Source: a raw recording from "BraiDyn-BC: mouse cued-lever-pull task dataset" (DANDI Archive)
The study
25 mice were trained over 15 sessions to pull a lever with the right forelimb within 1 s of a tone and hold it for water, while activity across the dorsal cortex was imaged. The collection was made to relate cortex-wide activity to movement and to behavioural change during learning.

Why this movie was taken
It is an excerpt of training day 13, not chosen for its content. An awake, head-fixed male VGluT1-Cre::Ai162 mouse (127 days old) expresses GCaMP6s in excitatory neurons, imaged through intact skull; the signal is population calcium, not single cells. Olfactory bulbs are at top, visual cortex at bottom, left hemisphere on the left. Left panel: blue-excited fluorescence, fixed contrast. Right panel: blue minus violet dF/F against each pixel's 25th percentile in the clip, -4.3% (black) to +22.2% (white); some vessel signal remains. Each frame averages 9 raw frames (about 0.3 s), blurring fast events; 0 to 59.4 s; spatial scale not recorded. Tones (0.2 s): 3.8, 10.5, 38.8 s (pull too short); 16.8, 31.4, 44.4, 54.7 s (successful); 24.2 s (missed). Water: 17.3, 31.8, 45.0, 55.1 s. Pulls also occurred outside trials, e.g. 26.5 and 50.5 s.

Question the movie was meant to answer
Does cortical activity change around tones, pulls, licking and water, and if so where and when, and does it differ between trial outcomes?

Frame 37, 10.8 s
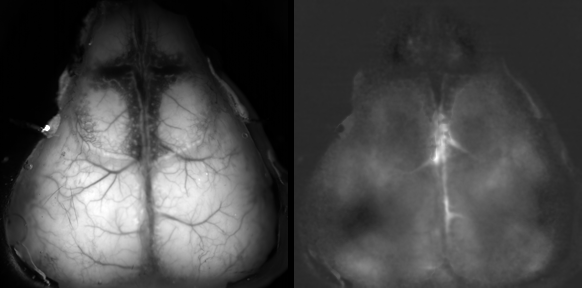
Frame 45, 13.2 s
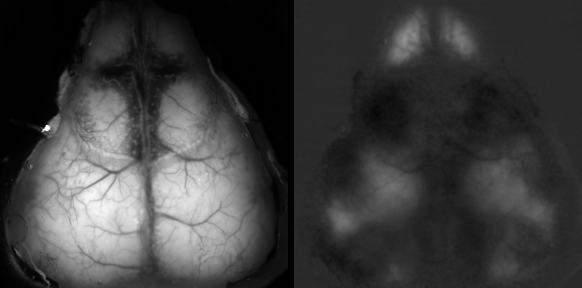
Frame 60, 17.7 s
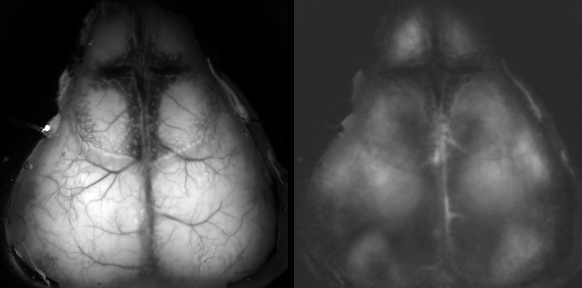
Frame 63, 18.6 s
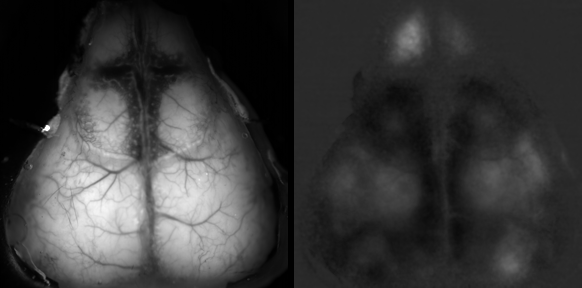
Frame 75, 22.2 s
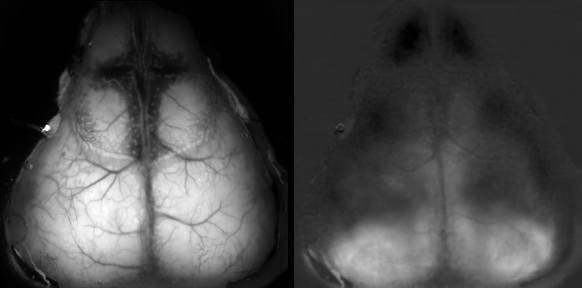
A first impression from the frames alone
The 'spontaneous' frontal patches may be a delayed after-effect of movement, 2 to 3 s after the last pull. Frames: paired anterolateral frontal patches stand out at 8.4, 15.0, 20.1 and 52.5 s while limb somatosensory cortex is well below baseline, and faintly at 37.2 s. A broader frontal rise occurs at 28.8 and 49.2 s. The notes called most of these internally generated. Lined up on the recorded pulls, they follow pulls at or ending near 6.0, 12.1, 17.8, 26.5, 33.9, 45.9 and 50.5 s by roughly 2 to 3 s. The clear exception is the 39.8 s pull end, after which frontal cortex stayed suppressed at 41.7 s. Inference: this could be a post-movement rebound, evaluation of the outcome, preparation for the next try, or a delayed blood-volume effect that darkens limb cortex and leaves frontal cortex relatively bright. Caution: pulls recur about every 7 s, so a similar delay could arise by chance.

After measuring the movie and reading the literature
Frontal cortex flashes recur even without lever pulls
Paired patches of activity at the front of the mouse cortex are real, and 5 of 7 in this one-minute clip came 1.5 to 3.5 seconds after a lever pull, but the same mouse showed 8 (somewhat weaker) in a minute with no pulls, so the delay is probably set by the dip in limb cortex after pulls and by the rhythm of the task rather than by an after-effect in frontal cortex.

The test that would settle this, whole sessions with long gaps between pulls, could not be run; what follows rests on six one-minute excerpts from four mice.

The frontal patches are real. At 8.4, 15.0 and 52.5 s both anterolateral frontal regions brighten together by 3-6% while limb cortex is below its resting level. They appear in blue alone at 4-7%, so the subtraction did not create them. Some details need correcting: at 20.1 s the patch is only starting, at 28.8 and 49.2 s limb cortex is not dark, and at 52.5 s the limb darkness comes mostly from the blood-flow correction.

The proposed meaning, a delayed after-effect of pulling, is not supported. Here 5 of 7 frontal-only events fall 1.5-3.5 s after a pull: unusual against shifted pull times (p=0.035), not against quiet moments (p=0.20). The average corrected frontal signal 2-3.3 s after pull end equals its null (p=0.42); blue alone is modestly high (p=0.022). Only 1.8 s of quiet time in the clip lies beyond 5 s after a pull, so it could hardly have shown anything else.

The other movies weigh more. The same mouse, resting before training with no pull recorded, shows 8 events in a minute against 7 here, a match that holds at most absolute thresholds although those events are weaker (median 3.8 against 5.3%). Mouse 105 shows them up to 19.5 s after a pull. In the four other clips with pulls, 2 of 33 events fall at 2-3.3 s against about 6 expected.

What does follow a pull in all three task clips with enough pulls is a limb trough, with its mean minimum at 2.4-2.7 s; frontal cortex bottoms near 1.2 s. Over four clips frontal bottomed first in 23 of 31 pull ends. The undershoot was not significant in the resting clip with pulls or in mouse 105. A frontal peak arriving during the limb trough stands out. Shifting frontal against limb activity yields as many frontal-only peaks (7 against 7.4), so their pairing needs no special event. The 3-4 s intertrial interval, restarted by pulls, confines quiet time to just before tones.

I therefore favour ongoing frontal fluctuations made visible by the limb trough (about 65%, inferred). Their cause is untested; facial movement could drive them. A task-specific rebound remains possible.

The source paper says secondary motor cortex recovers faster than limb areas after a pull. Anterior M2 activation in the 3 s after self-driven walking stops is published, and lever-pull imaging work warns that recent pulls impose slow rhythms on cortex. The result is mainly a caution about timing read from one minute.

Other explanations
1. True post-movement frontal rebound or outcome signal in the trained task (about 15%). For: 5 of 7 events, p=0.035 by circular shift; frontal blue p=0.022; weaker events in the no-pull clip; mouse 54 5 of 10 at 1.5-3.5 s (p=0.10); published anterior M2 increase in the 3 s after spontaneous walking stops. Against: p=0.20 against quiet frames; corrected average at null (p=0.42); in the other day-13 clip with enough pulls frontal is below null, 1.17 against 3.55; peaks without pulls.

2. Anticipation of the next tone or preparation for the next pull (about 10%). For: main average rises to 3.8% at 1.5 s before the tone; mouse 53 reaches 9.0% at 0.3 s before (not tested at those lags). Against: the window 2.4-1.2 s before the tone is no different from null in four of four task clips (p=0.49, 0.34, 0.27, 0.59); peaks occur at rest without tones.

3. Artefact making frontal cortex look bright (under 5%). Against: frontal patches are in blue alone; averaging 9 frames (0.3 s) cannot create a 2-3 s delay (inference). It does contribute to the limb half: limb violet overshoots at 2.7 s, and 'below baseline' depends on each clip's 25th percentile. Frontal violet is also slightly high at 2-3.3 s (p=0.028), so blue alone could include a small blood-volume part, which fits the corrected average being at null.

4. Untracked orofacial, whisker or grooming movement (not testable; overlaps the leading reading). Load at events is low (median 0.2 against 0.7), but the load sensor does not see the face, and choosing low-limb frames selects stillness.

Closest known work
Nearest: PMC10120783 (opened): widefield calcium imaging; in the 3 s after spontaneous locomotion stops, a 'unique increase in anterior M2 activation'. Same: frontal activation in the seconds after self-driven movement ends. Differs: walking, Thy1-GCaMP6f, node averages; the passages read do not ask whether similar frontal peaks occur away from movement. What is left as new here is small: the ordering of frontal and limb troughs after pull end (23 of 31 pull ends), and the equal count of frontal peaks without pulls.

PMC9671502 (opened): self-initiated lever pulls, widefield. Motor cortex has a negative phase from about 5 s before a pull, and slow oscillations are 'likely enforced by repetitive and stereotyped recent lever pulls', hence a 15 s lockout. Same: pull-cycle confound and slow suppression. Differs: aligned to pull onset; parts read describe no frontal-only patch.

PMC12307678 (source, opened): MOs recovers faster than MOp/SSp after a pull, consistent with frontal falling before limb; differs in onset alignment and no undershoot reported.

PMC5328594 (opened): spontaneous cortex-wide motifs in awake and anaesthetised mice; anterolateral frontal patches after pulls not addressed in passages read.

PMC12871110 (abstract opening only): cortex-wide motifs around spontaneous forepaw movements.

Kondo & Matsuzaki 2021 (cited by the source; not opened): outcome history with movement in frontal cortex; a lead only.

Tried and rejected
Pull-offset averages in corrected, derived blue and derived violet signals with circular-shift nulls. Peak-latency counts with two nulls and 12 threshold combinations: main 4-6 events against 1.7-2.9 expected; mouse 53 0 throughout; mouse 105 0-1; post-training rest 0-1; mouse 54 1-4 against 0.9-2.2. Tone-aligned averages: nothing at 2.4-1.2 s before tones. Added on rechecking: absolute thresholds, event amplitudes, frontal-against-limb shift null, event rate by time since pull.

Dropped on rechecking: the firm claim that the patches are one distinct network state, because the shift null gives as many frontal-only peaks by chance and the map similarity is partly circular.

Positive control: at pull offset limb is above null in main (p=0.017), mouse 53 and post-training rest (both p below 0.006), but not in mouse 54 (p=0.18), where pulling and licking are dense.

Not testable here: whole-session pulls, face video, outcome split, fast events. Violet near 405 nm may not be fully calcium-independent (established knowledge), so derived violet may not be pure blood volume. ROIs in other mice were placed by eye.

